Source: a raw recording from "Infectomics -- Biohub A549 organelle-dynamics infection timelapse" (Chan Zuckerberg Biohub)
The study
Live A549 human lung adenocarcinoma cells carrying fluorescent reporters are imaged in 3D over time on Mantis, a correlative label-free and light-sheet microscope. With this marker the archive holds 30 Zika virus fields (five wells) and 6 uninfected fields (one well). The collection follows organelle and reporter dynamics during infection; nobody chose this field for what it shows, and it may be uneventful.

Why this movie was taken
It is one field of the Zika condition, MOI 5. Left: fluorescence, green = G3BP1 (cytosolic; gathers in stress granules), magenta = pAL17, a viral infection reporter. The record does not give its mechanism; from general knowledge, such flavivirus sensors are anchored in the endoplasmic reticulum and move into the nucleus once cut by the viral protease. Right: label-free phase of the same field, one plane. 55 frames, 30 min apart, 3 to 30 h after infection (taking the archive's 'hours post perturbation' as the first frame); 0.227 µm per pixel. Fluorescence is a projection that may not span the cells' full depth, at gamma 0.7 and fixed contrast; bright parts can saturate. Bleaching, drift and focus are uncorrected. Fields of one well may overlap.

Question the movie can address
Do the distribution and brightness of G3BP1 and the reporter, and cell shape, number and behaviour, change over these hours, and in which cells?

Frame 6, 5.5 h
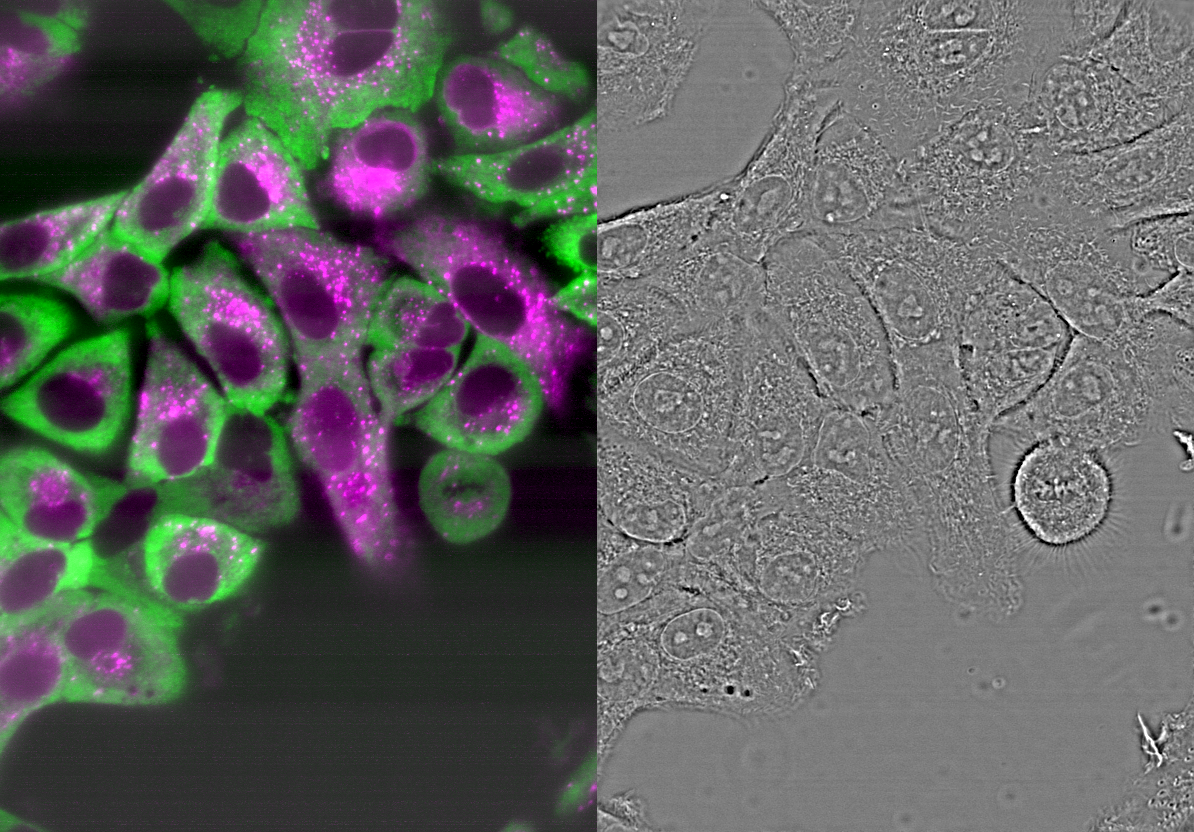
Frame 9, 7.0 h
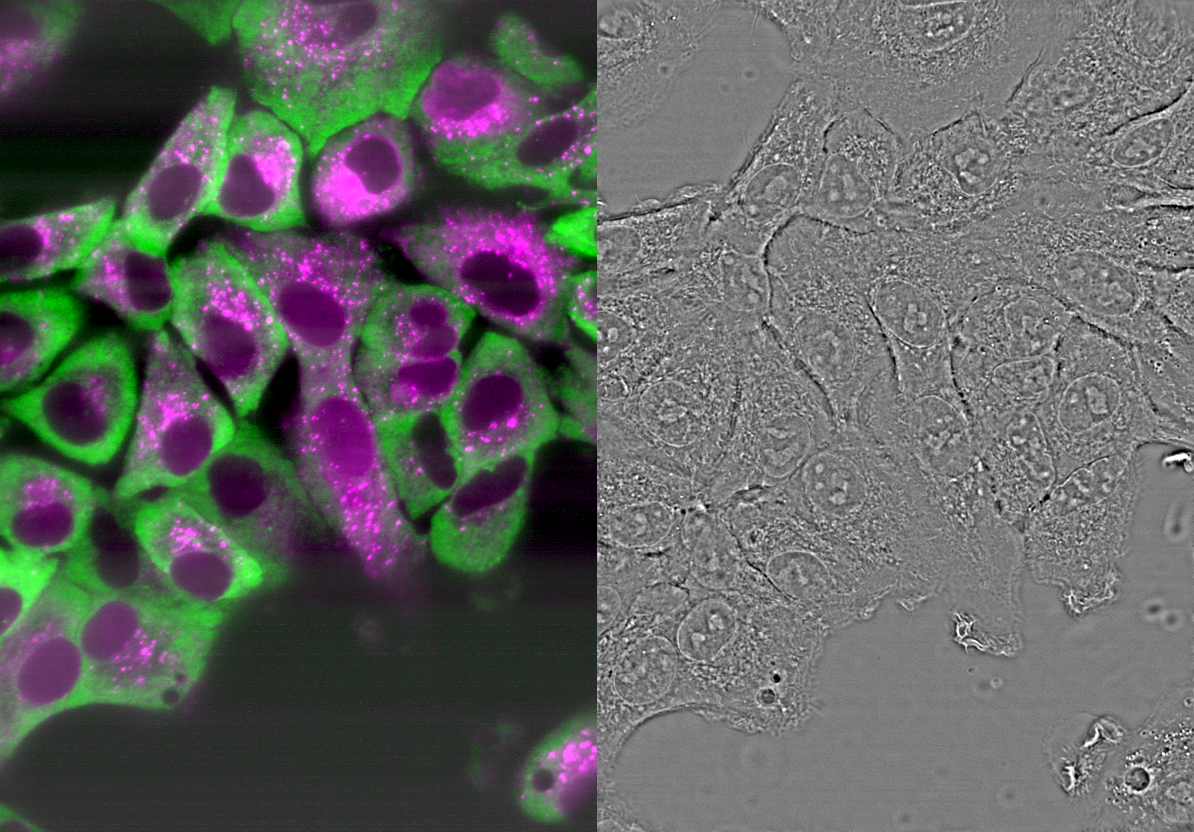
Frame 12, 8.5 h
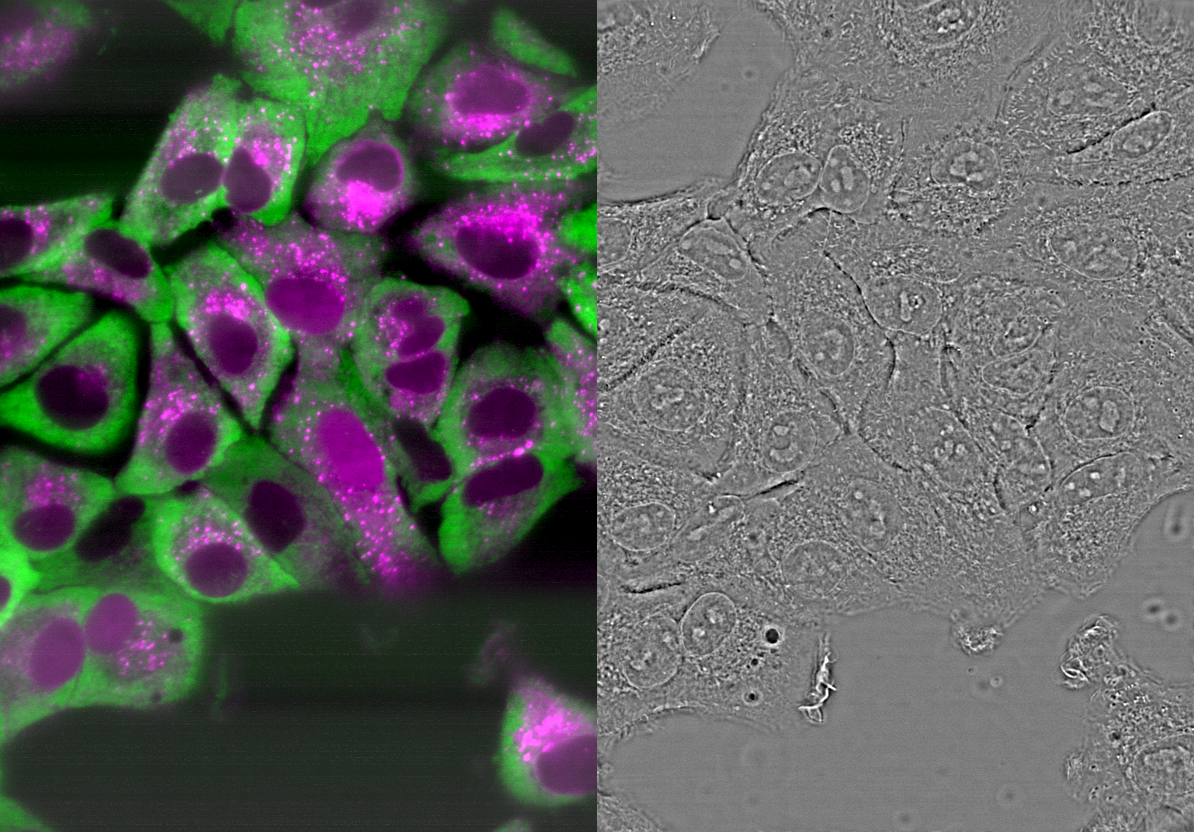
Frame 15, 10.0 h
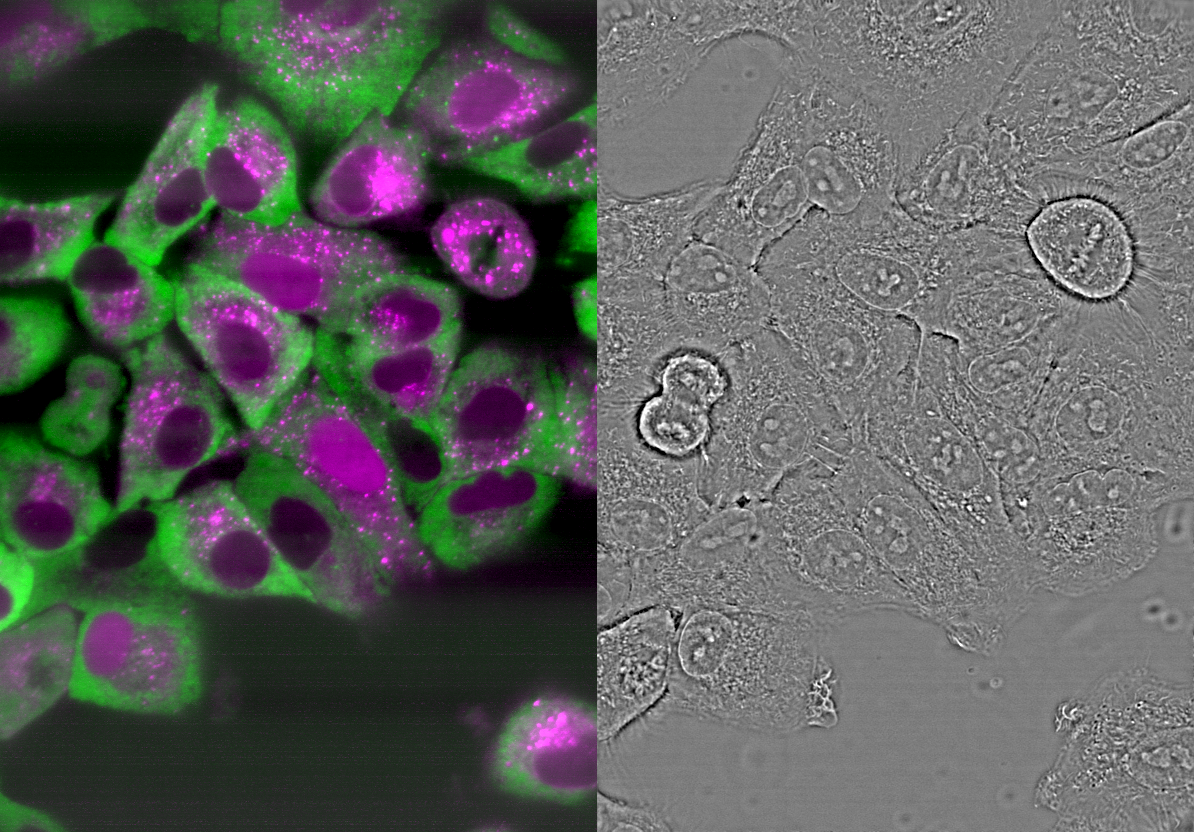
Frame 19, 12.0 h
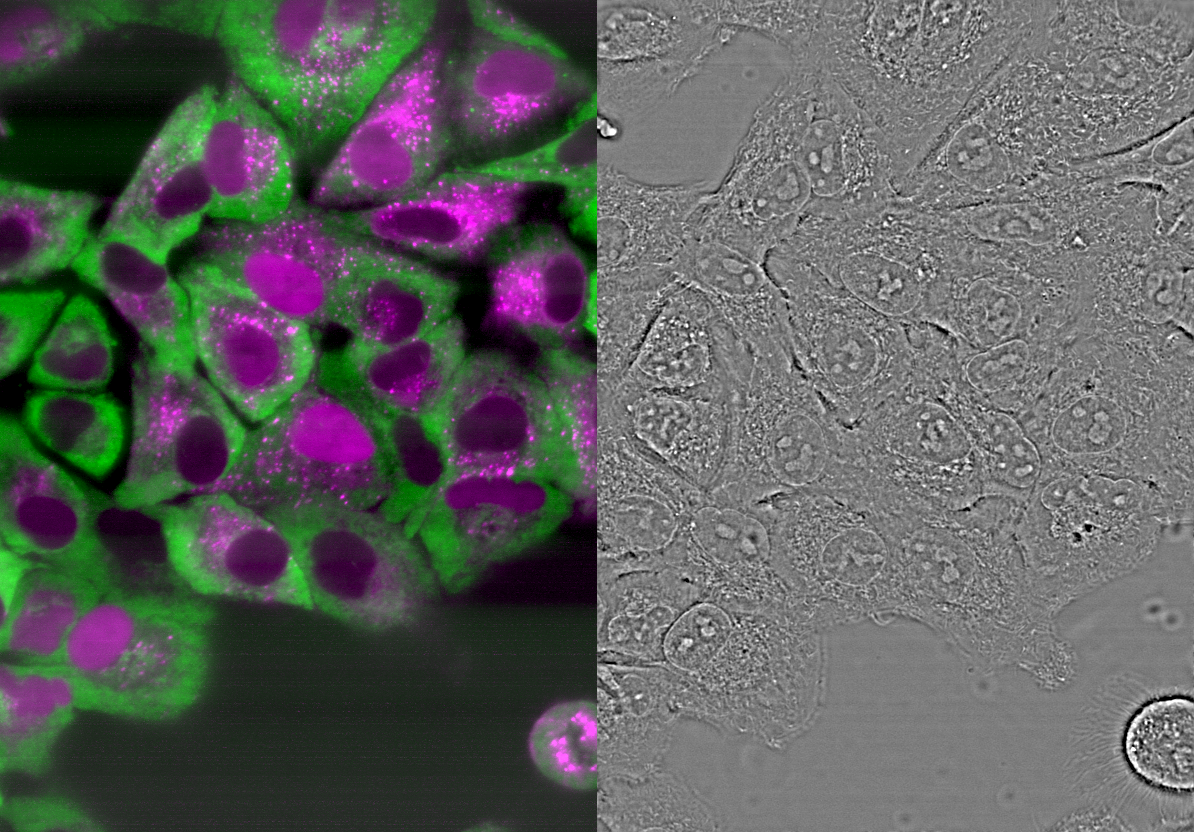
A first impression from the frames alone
Reporter-positive state appears to run in families: sister cells turn positive, or stay dark, together. Tracing by eye, both daughters of the 5.5 h metaphase cell gain nuclear pAL17 and form G3BP1 granules at about 17-18 h. Both daughters of the top mother gain nuclear pAL17 by about 12-14 h. Both daughters of the left cell that divided at 10 h show a G3BP1 patch by 12 h and granules at 15.0 and 15.5 h. Conversely, both daughters of the 3.5 h sphere, and both daughters of the pAL17-rich cell in metaphase at 10 h, stay dark. No clearly discordant pair is visible. Inference: whether a cell becomes positive, and roughly when, may be fixed in the mother before division, by inherited replicating virus or by an inherited permissive state. The first pair divided near 5.5-6 h, more than 10 h before their granules. The notes follow these cells separately and never join them as lineages. Sisters also inherit reporter levels and sit close together, and the families are few.

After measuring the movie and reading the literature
Sister cells usually share their Zika reporter state
In 19 of 20 divisions of cells that still looked uninfected during Zika infection movies, the two daughters ended in the same state, both with the infection reporter on or both with it off, but whether they inherit the virus itself was not tested.

The tests that would establish the cause could not be run: no viral stain, no blinded scoring, no reporter-matched neighbour test over all 30 fields. What follows is about shared state, not proven inheritance of virus.

In this movie the reader's five families are true sister pairs. Three became positive in both daughters and two stayed dark in both. Mothers of the positive pairs had dark nuclei, N/C 0.46-0.77, so the outcome was not simply a bright nucleus being split. The reader omitted a later dark pair and one ambiguous faint pair.

Across this and four other Zika fields, 19 of 20 pairs with dark mothers were concordant: 8 both positive, 11 both dark. Shuffling within field expects 8.6 discordant (p=0.00025). Late divisions are biased to spared cells, but divisions up to 12 h still give 12 of 13 (p=0.001). The clearest delay is in C5, where a cell divided near 9 h and both daughters brightened at about 17-19 h. In B6, daughters of an 18 h division brightened within a few hours of each other.

Three results cut the other way. In B6, sisters from a division near 12 h stayed dark until about 26 h, then only one brightened. In C5, neighbours agreed in 6 of 6 comparisons, so that field cannot separate lineage from place; elsewhere they agreed in 5 of 15. And onsets could be compared in only 4 of 8 positive pairs, differing by 0-4 h, so a shared clock is weakly supported. The p values treat clustered families as independent and are optimistic.

Could the data handling make this? The projection can lay reticulum over a nucleus, which limits faint cases, but the bright nuclei are sharply outlined and the sampled uninfected movie shows no such state. Gamma and saturation affect amplitudes, not on or off in clear cases. Where daughters' lobed nuclei touch, as in one C5 pair, assigning lobes to a daughter is uncertain. The 30 min interval limits timing. The field edge already produced one false discordant pair, which I removed.

The simplest reading is that mothers infected before mitosis pass virus to both daughters. An inherited host state, with precedent in A549 and adenovirus (PMC11542551), and shared local exposure remain open. My searches found no flavivirus sister-cell analysis. What is left as new is live sister pairs followed through division during Zika infection: a new case of a known kind.

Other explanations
1. Inherited permissive or resistant host state: about 20%; may co-act. For: heritable susceptibility is published in A549 with adenovirus; dark pairs persist at nominal MOI 5. Against: the B6 exception shows a long-dark pair was not uniformly refractory. Needed test, not possible here: viral RNA stain at mitosis.

2. Shared neighbourhood, sisters infected separately by similar local exposure: about 20%. For: C5 neighbours 6 of 6 agree. Against: 5 of 15 elsewhere. The proper distance- and reporter-matched test across all 30 fields was not run.

3. Shared reporter level or threshold: about 5%. For: sisters inherit pAL17, which affects detectability. Against: a pAL17-rich family stays dark while the pAL17-poor left pair turns positive with granules. No quantitative matching done.

4. Selection: late divisions of still-dark mothers are enriched for spared cells. Real: 6 of the 7 pairs dividing after 12 h are dark-dark. Divisions up to 12 h still give 12 of 13 concordant.

5. Tracking or scoring error. A seemingly discordant C6 pair came from two different mothers at the frame edge and was excluded. Several tracks failed and were scored from image sheets.

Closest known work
Nearest opened: PMC11542551 (passages). Adenovirus in A549 clones, Luria-Delbrück fluctuation test: heritable cell states with memory over 9 weeks set susceptibility. Same: A549; infection outcome runs in lineages. Differs: DNA virus, clones infected after expansion, no live sister tracking. Left as new: sister pairs followed through division during a Zika infection.

PMC9640912 (opened, a check, passages): ER-anchored NLS reporter released by flavivirus protease; nuclear signal from about 8 h in DENV-infected cells, not in mock. Same reporter logic; no sister analysis in the passages returned for division words.

Abstracts only: PMC7018508 and PMC6418128, sister correlations without virus; PMC12548406, hepatitis D and cell mitosis; PMC6613768, Zika and stress granules.

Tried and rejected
- Nuclear N/C histograms alone: gap detections contaminate them; uninfected N/C exceeds 1.2 in 7-14% of detections.
- Fully automatic tracking and onsets: tracks jump after death or crowding; onsets missed in 4 of 8 both-positive pairs and false in two dark pairs. In one B5 dark pair both tracks merged onto one nucleus, and in another one track degraded; both were scored from sheets.
- Apparent C6 discordant pair: not sisters.
- Excluded: mothers already or nearly positive (B6 two, C6 one, B5 one, lower-left main), the faint 16 h main pair, and pairs not followable.
- Touching discordant pairs present at frame 1 (main top left; B5 lower left): not counted, as no division was seen. If they are sisters from a division before filming, they speak against inheritance from before infection.
- First segmentation run timed out.
- Not run: blinded scoring, reporter-matched neighbour test, sister scoring in the control, corrected Fisher test.

